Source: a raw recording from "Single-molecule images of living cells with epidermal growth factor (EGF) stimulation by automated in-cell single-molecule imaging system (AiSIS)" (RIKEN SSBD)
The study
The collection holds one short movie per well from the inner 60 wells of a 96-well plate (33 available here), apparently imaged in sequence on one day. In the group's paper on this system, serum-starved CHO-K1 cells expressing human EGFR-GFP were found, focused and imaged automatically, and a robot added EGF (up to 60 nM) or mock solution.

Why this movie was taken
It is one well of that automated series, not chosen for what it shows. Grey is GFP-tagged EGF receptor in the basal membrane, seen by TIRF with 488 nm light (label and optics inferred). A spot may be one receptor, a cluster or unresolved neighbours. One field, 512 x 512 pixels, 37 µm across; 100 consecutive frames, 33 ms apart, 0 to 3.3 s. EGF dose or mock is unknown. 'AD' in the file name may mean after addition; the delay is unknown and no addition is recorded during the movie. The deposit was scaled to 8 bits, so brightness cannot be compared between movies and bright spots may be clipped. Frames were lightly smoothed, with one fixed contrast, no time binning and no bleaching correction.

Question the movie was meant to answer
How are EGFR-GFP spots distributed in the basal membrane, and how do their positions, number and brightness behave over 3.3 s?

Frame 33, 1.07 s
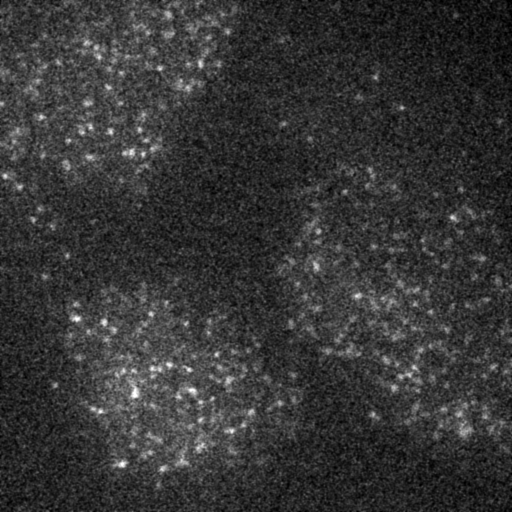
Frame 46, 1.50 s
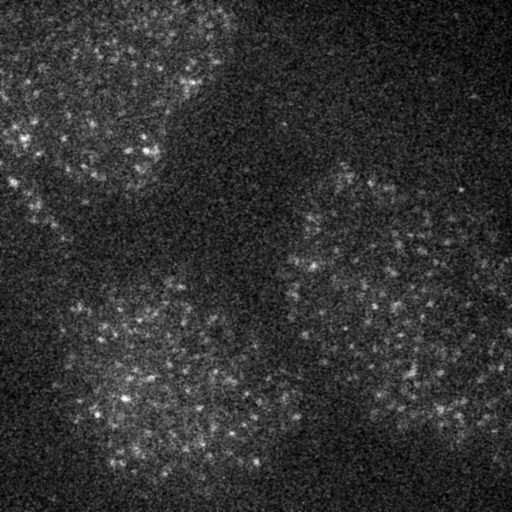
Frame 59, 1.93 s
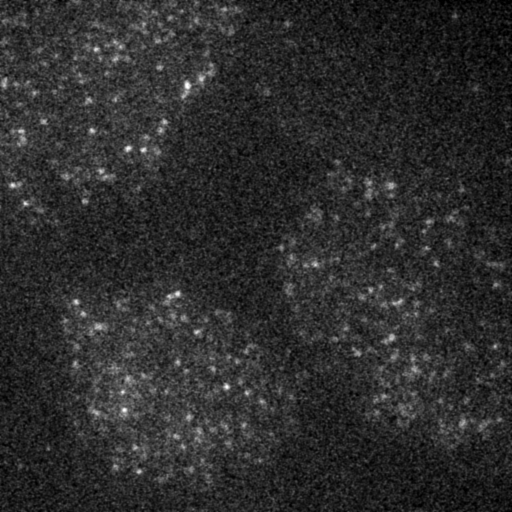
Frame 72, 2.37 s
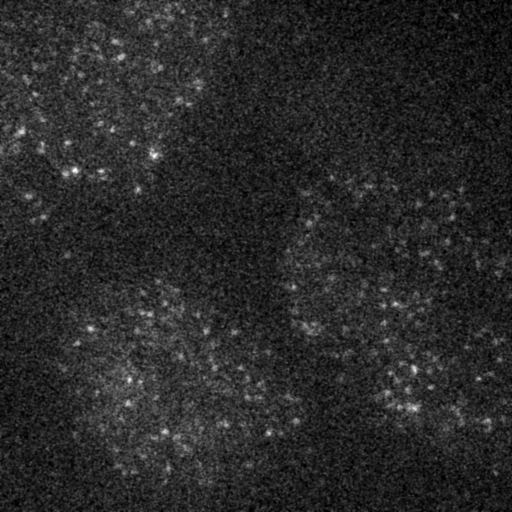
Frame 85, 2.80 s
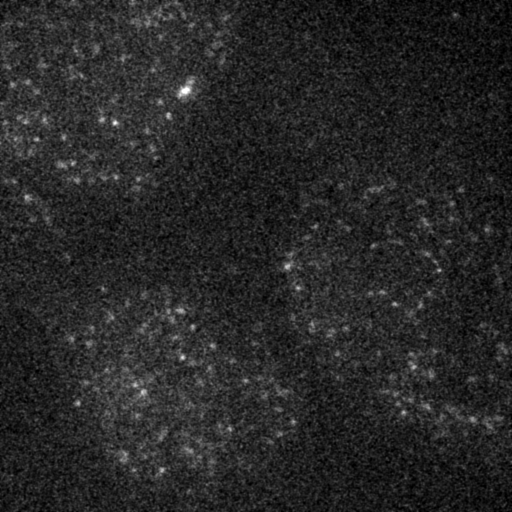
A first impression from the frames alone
One fixed stretch of cell edge brightens repeatedly and then resolves into a row. Seen: receptor signal at this margin returns to nearly the same place, by eye within a few tenths of a micrometre: near 0.93 and 1.20 s, strongly at 1.6–2.1 s, weakly around 2.4–2.5 s, then as the brightest structure in the field at about 2.7–2.9 s, before a row of spots lines the edge. Bleaching cannot produce gains. Inference: the fixed position argues against unrelated passing vesicles or chance encounters. An edge structure is more likely, such as a fold, small ruffle or adhesion rim whose height or receptor content fluctuates within about a second, or a repeatedly used delivery site. The pulses are unexplained by the background.

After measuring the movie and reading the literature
Receptor patch at a cell edge flares once
In one of three cells in a single movie, a one-micrometre patch just inside the edge stayed bright with EGF receptor signal for over a second, dimmed, then brightened more than any other patch before breaking up into a line of spots; the cause is untested, and chance meeting of receptor clusters is not excluded.

What cannot be tested comes first. There is no membrane dye, actin or height channel, the treatment is unknown, and no other movie could be opened. The cause of this event is therefore untested, and the count is one surge, at one site, in 1 of 3 cells.

What is seen: the gap-facing margin of the upper cell carries a bright patch of receptor signal. It rises to a plateau at about 0.8 s and holds to 2.2 s while the cell around it bleaches. It dips near 2.3 s, then climbs about fourfold to a clipped peak at 2.9 s. No other place in the field rises as much late in the movie: 79 units here against 42, 35 and 37 for the rest of this cell and the two others. The ranking holds at two other disc sizes and without time smoothing.

The first reader's 'repeated pulses' are not supported: this is one plateau, one dip and one surge. The position is only roughly constant. The features at 1.9 and 2.5 s agree within about 0.05 µm, but the 0.93 s event is about 0.75 µm away. A fixed place does not rule out chance, because simulated diffusing spots stay as bright for as long.

Whether the surge itself exceeds chance is open. Simulated single spots never matched it (0 of 80; 0 of 50). With many fourfold clusters, 16 of 100 fields did, though those fields fluctuated more than the real cell.

The surge equals about ten typical spots. The visible surround is not depleted. Afterwards the patch spreads along the edge into a row, but keeps only 45-60% of its signal where cell decay predicts 77%. The spot does not simply resolve into the row.

A small fold or rim of membrane moving in the evanescent field is my preference, as membrane topography is known to mimic receptor clusters (PMC11217499). Against it, spots join before the peak and part after it, so gathering at a temporary trap, known for EGFR at immobile sites (PMC4648588), is close behind.

Could handling of the data have made it? TIRF projects membrane height and layers into one plane, and that is exactly the preferred explanation. There is no time averaging. The 0.8-pixel smoothing and the fixed contrast cannot create a fourfold local rise; clipping lowers it. Drift is under 0.06 µm, the field mean is flat within about 1% around the peak, and no frames are duplicated. Excerpting matters: 3.3 s shows one surge, chosen because it looked striking.

The source-paper passages read describe no such event. It is real as a single brightening, probably ordinary, and of low interest.

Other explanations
1) Mobile receptors and clusters gathering at a temporary edge trap, partly supplied by unbleached receptors from the upper surface round the rim, about 28%. For: spots merge at frames 79-82 and part at 88-94; one bright feature keeps its place within about 0.05 µm before and after the dip; 0.16 µm²/s in the source paper allows sub-micrometre travel in 0.5 s; in this cell the 12-24 px band rises from 0.73 to 1.17 of the interior. Against: no visible depletion; that ratio falls in cell 4 (0.80 to 0.70) and rises only 0.64 to 0.76 in cell 10. The upper membrane cannot be seen.

2) Chance overlap of diffusing spots and clusters, about 20%. For: random walkers match the earlier brightness and persistence (site mean 2.71, minimum 1.60; simulated field maxima average 2.5-2.9 and 2.1-2.4). With 30-60% of the signal in fourfold clusters, 16 of 100 simulated fields reach the observed rise. The site was picked as the most striking in the field. Against: 0 of 80 and 0 of 50 fields without clusters reach it, and the clustered simulations fluctuate too much elsewhere (p50/p99 about 11-15/42-54, real 6.5/31).

3) Delivery by a multi-receptor vesicle or tubule, about 11%. For: compact at frame 82, then spread along the edge. Against: a gradual rise over about 15 frames, on an already bright place.

4) Imaging artefact, about 3%: see full report.

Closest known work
Nearest opened: PMC11217499 (opened in part): membrane folds and ruffles make evenly distributed membrane proteins look clustered in TIRF single-molecule imaging. Same: proposed cause of a bright patch. Differs: transferrin receptor and CD59 in HT29 cells, localisation maps, no sub-second edge brightening in the passages read.

PMC4648588 (opened in part): EGFR alternates between free, confined and immobile states on a seconds scale and aggregates in coated pits, also without ligand. Same: receptors gathering at a fixed site and leaving. Differs: no edge surge in the passages read.

PMC6076334 (opened in part): same system, statistics over tracked spots and cells.

Abstracts only: PMC10170156 (unliganded EGFR confined in tetraspanin nanodomains); PMC5525284 and PMC4217495 (vesicle fusion delivering membrane proteins or receptors); PMC11507850 (membrane ruffle review).

Left as new: only the size and sub-second timing of one event for EGFR-GFP at a CHO-K1 edge.

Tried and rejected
Repeated pulses at one place: rejected; one plateau, one dip and one surge.
Fixed place as proof against chance: rejected; random walkers give equally persistent bright loci.
Surge beyond chance: not established. All-frame simulations gave rises up to 82 at D=0.3, but could draw on denser early frames. Late-only simulations without clusters never reached it: 0 of 80, 0 of 50. Adding fourfold clusters, 16 of 100 did, 10 of those in the most extreme setting. That went against my first draft, which set chance at 10%.
Bright spot simply redistributing into the row: rejected; signal is not conserved.
Field-wide edge enrichment explaining the row: not supported across cells.
Fold against inflow by annulus depletion: none found, but the upper membrane is unseen, so not decisive.

